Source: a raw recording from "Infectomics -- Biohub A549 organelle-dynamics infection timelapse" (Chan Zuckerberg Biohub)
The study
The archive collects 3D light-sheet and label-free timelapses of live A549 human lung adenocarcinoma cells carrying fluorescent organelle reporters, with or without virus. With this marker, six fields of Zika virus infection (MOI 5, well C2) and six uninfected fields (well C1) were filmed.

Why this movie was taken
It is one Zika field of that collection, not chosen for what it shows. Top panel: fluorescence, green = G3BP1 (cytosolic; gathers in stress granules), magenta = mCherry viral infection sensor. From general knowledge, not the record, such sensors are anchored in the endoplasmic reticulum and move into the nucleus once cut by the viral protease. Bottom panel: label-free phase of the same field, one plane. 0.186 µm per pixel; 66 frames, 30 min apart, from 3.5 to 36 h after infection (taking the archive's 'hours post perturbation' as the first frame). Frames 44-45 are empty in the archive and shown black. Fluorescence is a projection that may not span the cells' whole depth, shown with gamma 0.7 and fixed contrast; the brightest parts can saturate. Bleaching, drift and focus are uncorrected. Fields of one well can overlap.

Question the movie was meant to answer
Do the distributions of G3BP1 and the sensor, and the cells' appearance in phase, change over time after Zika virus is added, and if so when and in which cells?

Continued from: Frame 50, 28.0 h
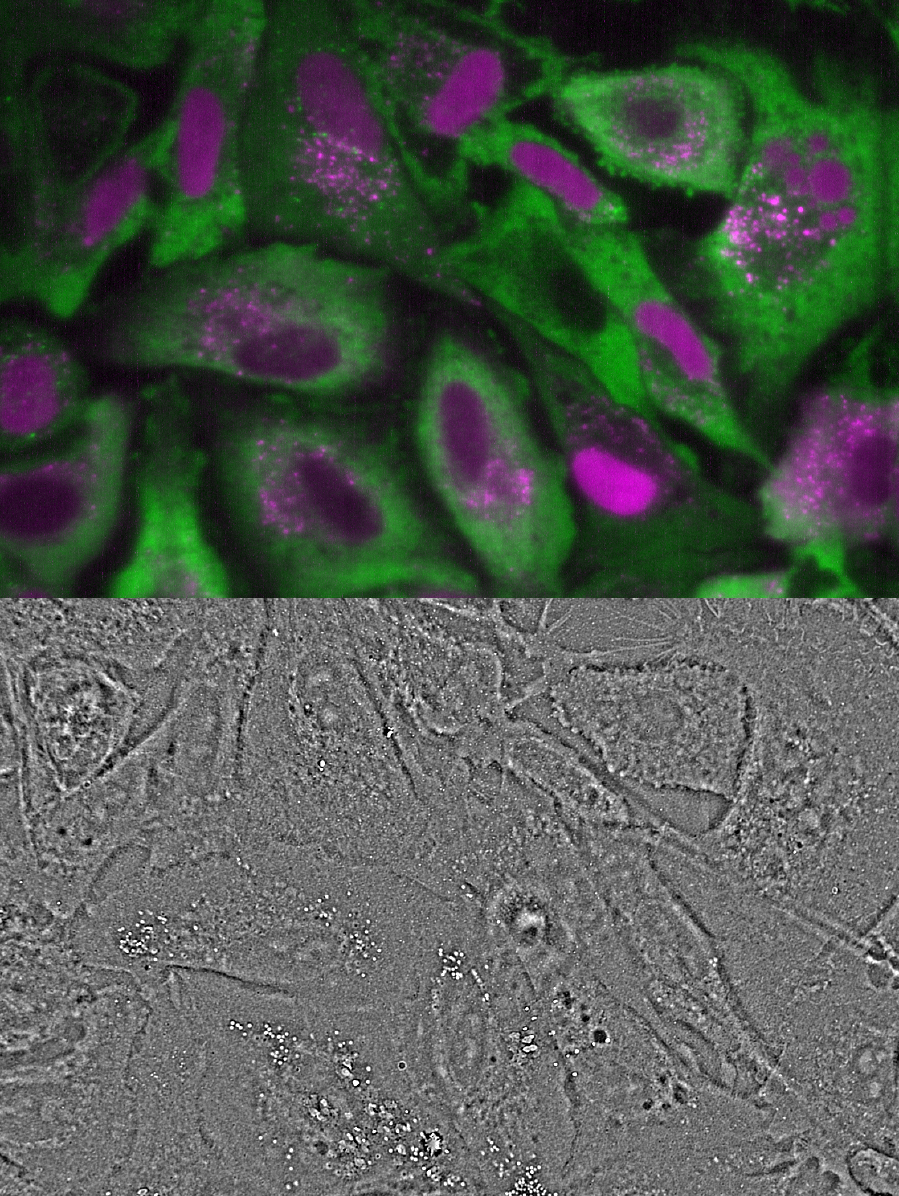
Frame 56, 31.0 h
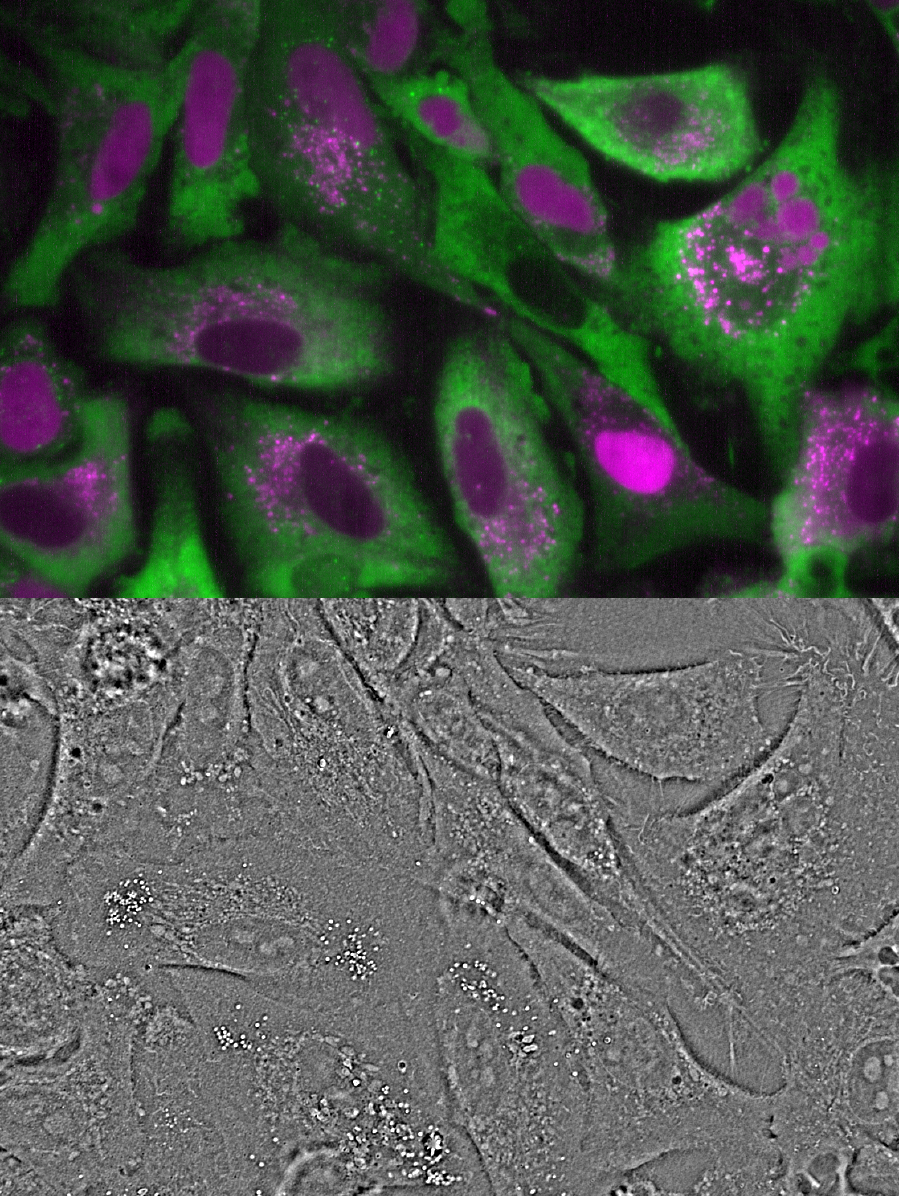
The upper-corner cell finishes dying while a file of living cells migrates past the sensor-poor cell. The dying cell still keeps its spread footprint at 28.0 h, collapses by 28.5 h, and by 29.0 h is a clump of coarse granules. A living neighbour then spreads its G3BP1-filled cytoplasm into the vacated space; engulfment is not shown.

The cell with the formerly bean-shaped nucleus leads its nucleus roughly 34 µm forward in three hours, drawing its rear into a thin tail that is still anchored at 30.5 h. By 31.0 h the tail has snapped back to a blunt end, leaving strands in phase. Slow stretching followed by abrupt release fits actomyosin tension against rear adhesions. The two cells ahead move the same way, suggesting streaming.

The brightest nucleus keeps filling with sensor, gaining about a quarter since 28.0 h and reaching almost seven times its starting level, so release of sensor there is continuing rather than finished. This strengthens its case for infection.

In the multilobed cell, sensor puncta gather into a coarser cluster beside the nuclear lobes, possibly lysosomes, without clear stress granules. The large spread cell still holds 35–45 G3BP1 foci, and the left-edge cell a smaller number.

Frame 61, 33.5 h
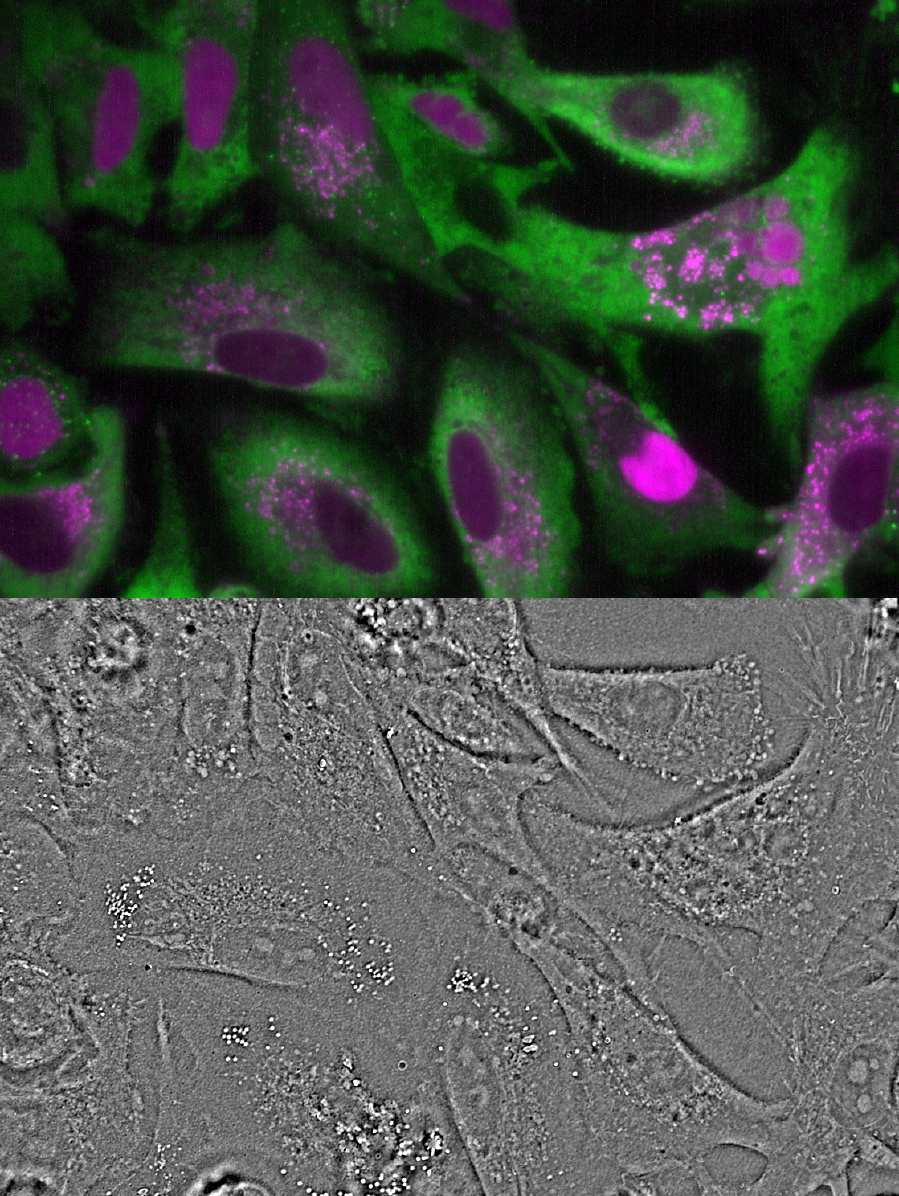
The cell with the brightest nuclear sensor now approaches saturation, so its protease case is the strongest in view, and its nucleus also deforms. The smooth oval develops a notch from about 32.5 h and is bean-shaped by 33.5 h. The notch faces a rounded juxtanuclear zone poor in G3BP1 and edged by sensor signal. In other Zika-infected cells, compact replication compartments and a rearranged cytoskeleton can indent nuclei this way, but a centrosome-Golgi region or migration forces could do the same, so the notch itself is weak evidence.

The migrating file continues: the cell that snapped its tail leads its nucleus roughly 30 µm toward the upper edge, and the sensor-poor cell follows, thinning its rear. The small-nucleus cell beside their path carries surface blebs and becomes three-lobed by 33.5 h, perhaps through squeezing.

The multilobed cell draws its margins into concave arcs between spread arms, as expected from contractility between adhesions. Its sensor puncta become coarser, probably through lysosome clustering or fusion.

Stress granules continue to build in one cell and persist in another: the sensor-positive cell at the left edge goes from about ten foci to nearly thirty, while the large spread cell keeps about 30.

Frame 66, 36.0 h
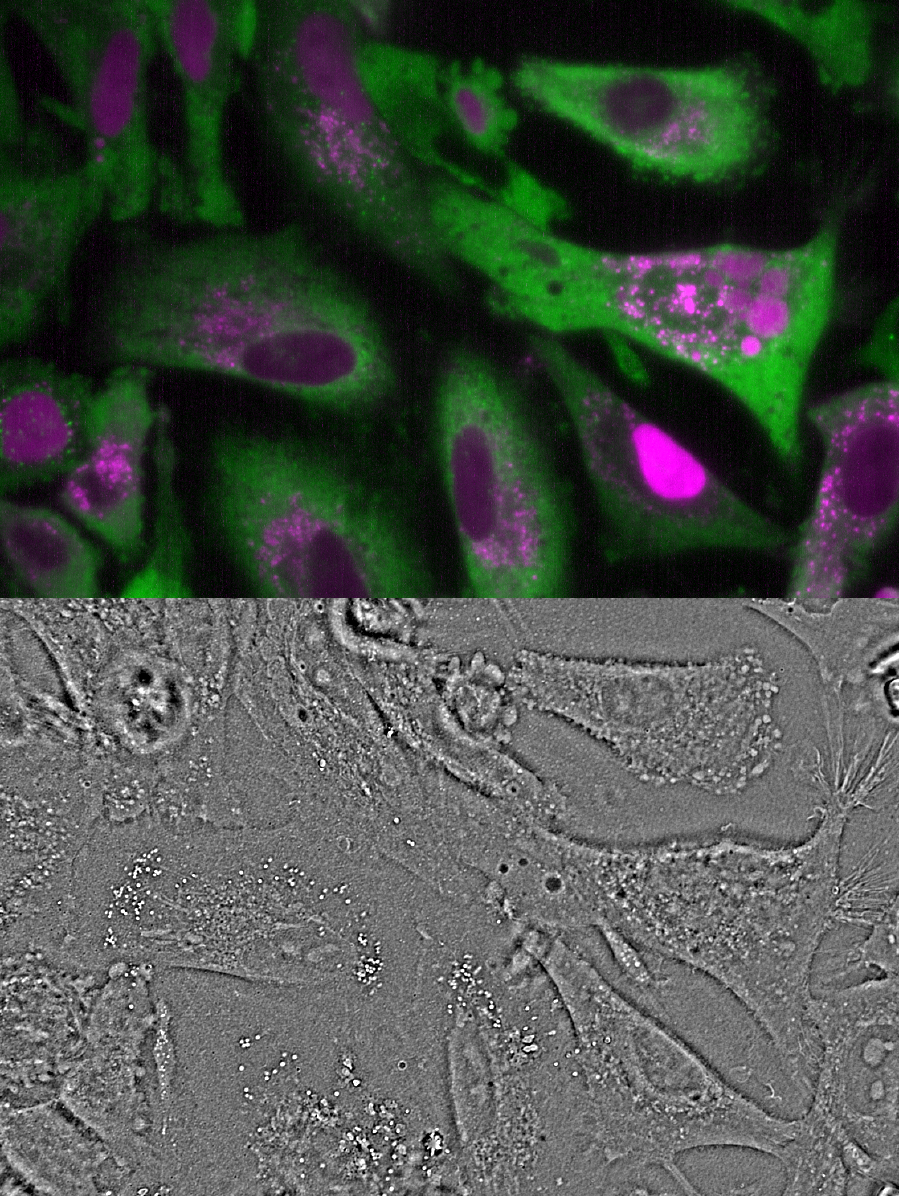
The last hours bring another division and perhaps another death, while the infection-like signals stay confined to some cells. In the lower-left group, one cell loses its nuclear outline and rounds by 35.5 h, then gives two bodies by 36.0 h, each with a dark nucleus and a share of the sensor puncta, consistent with mitosis.

The formerly three-lobed nucleus becomes smaller as its cell retracts, rounds and is ringed by blebs at 36.0 h. Actomyosin-driven blebbing with a shrunken nucleus suggests early apoptosis, although it still retains G3BP1 and nuclear sensor, so reversible contraction remains possible.

The brightest-sensor nucleus saturates from 34.5 h. It fills its notch by about 34.5–35.0 h and becomes a smooth teardrop, so transient mechanical deformation fits better than a stable replication compartment.

The multilobed cell gains a bright round sensor-filled body beside its lobes, perhaps a micronucleus or swollen lysosome. Most cells keep diffuse G3BP1, but the large spread cell still has about 20 foci, fewer than before, and the left-edge cell keeps 25–30. The two granule-rich daughters and the upper compact cell end with nuclei as dim as those of uninfected cells. This unevenness favours differing infection or reporter states, without a viral marker to decide.

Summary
G3BP1 stays soluble while translation runs and condenses with mRNA when initiation stalls; protease cutting should let the sensor accumulate in nuclei. Cells migrated, reattached and divided throughout (completed divisions near 8.0–9.0, 15.5, 20.5, 22.0 and 36.0 h), and most kept diffuse G3BP1. One large cell assembled stress granules by 10.5 h and dissolved them by 12.0 h. The large spread cell instead formed about 40 small foci between 14.5 and 15.0 h and kept them, at up to about 50, until the end (about 20 at 36 h). The lower compact cell had small foci and a crescent from about 19.5 h, and a left-edge cell gained foci from about 26 h.

Nuclear sensor began rising near 10 h. Below the sensor-poor cell it was flat until 10.0 h, doubled by 12–12.5 h, reached four times its start by 19.5 h, paused, rose again from 26 h and saturated from 34.5 h. Several other nuclei rose two- to fourfold by 19–24 h, then levelled off or dimmed. The granule-rich lineage and the upper compact cell stayed flat.

The lower compact cell died by 26.5–28.0 h. The upper-corner daughter of the 15.5 h division failed from 19.5 h and was fragmented by 29.0 h. Another cell was shrunken and blebbing at 36.0 h, possibly early apoptosis.

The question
Yes for change, with cause still inferred. Nuclear sensor rises in many but not all cells from about 10 h. In three uninfected fields, sampled nuclei stay near starting levels through 36 h, and two cell lineages here stay flat, so bleaching, drift or general reporter build-up does not explain the rise. In a second Zika field of the same well, nuclei also brighten by 15 h, and G3BP1 foci and dead cells appear. A similar reporter in A549 cells first showed nuclear signal at 9.5 h after Zika and none in mock cultures (PMC5850402). Protease activity is therefore the likeliest cause. G3BP1 redistributes in a minority of cells, as a pulse (10.5–12.0 h) or lasting foci (from 15 h), with no comparable foci-filled cell seen in the uninfected fields. In phase, there is death, blebbing and remodelling but no field-wide cytopathic change. The control is one separate well, a viral antigen marker is missing, and sensor-poor cells may be unable to report.

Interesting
1. Stress granules took two forms: a pulse of about 1.5 h in one cell and more than 20 h of foci in another. Translation may recover in the first but stay partly blocked in the second. I am confident of both time courses, unsure that the lasting foci are classical stress granules. The pulsing cell seems to have had small nucleus-like bodies from 3.5 h, so its granules did not cause nuclear fragmentation. Test with TIA1 and eIF4G staining, eIF2α-phosphorylation imaging and PKR inhibition.

2. Both granule-rich sisters keep dim nuclei next to the cell whose sensor saturates. Infection state or reporter competence may be inherited through division. The contrast is measured, its cause uncertain. Test by tracking lineages, normalising nuclear to total sensor, staining viral antigen, and using a cleavage-resistant sensor or NS2B-NS3 inhibitor.

3. In the lower compact cell, nuclear sensor rose first, then a G3BP1 crescent and small foci appeared, then it died. In other Zika-infected cells G3BP1 colocalises with double-stranded RNA (PMC6613768), so the crescent could be a replication site, or an aggregate signalling damage. The order is clear in one cell, the link to death only suggestive. Test by correlating live imaging with double-stranded RNA, NS3 and TIA1 staining, and compare crescent frequency and survival in uninfected cells.

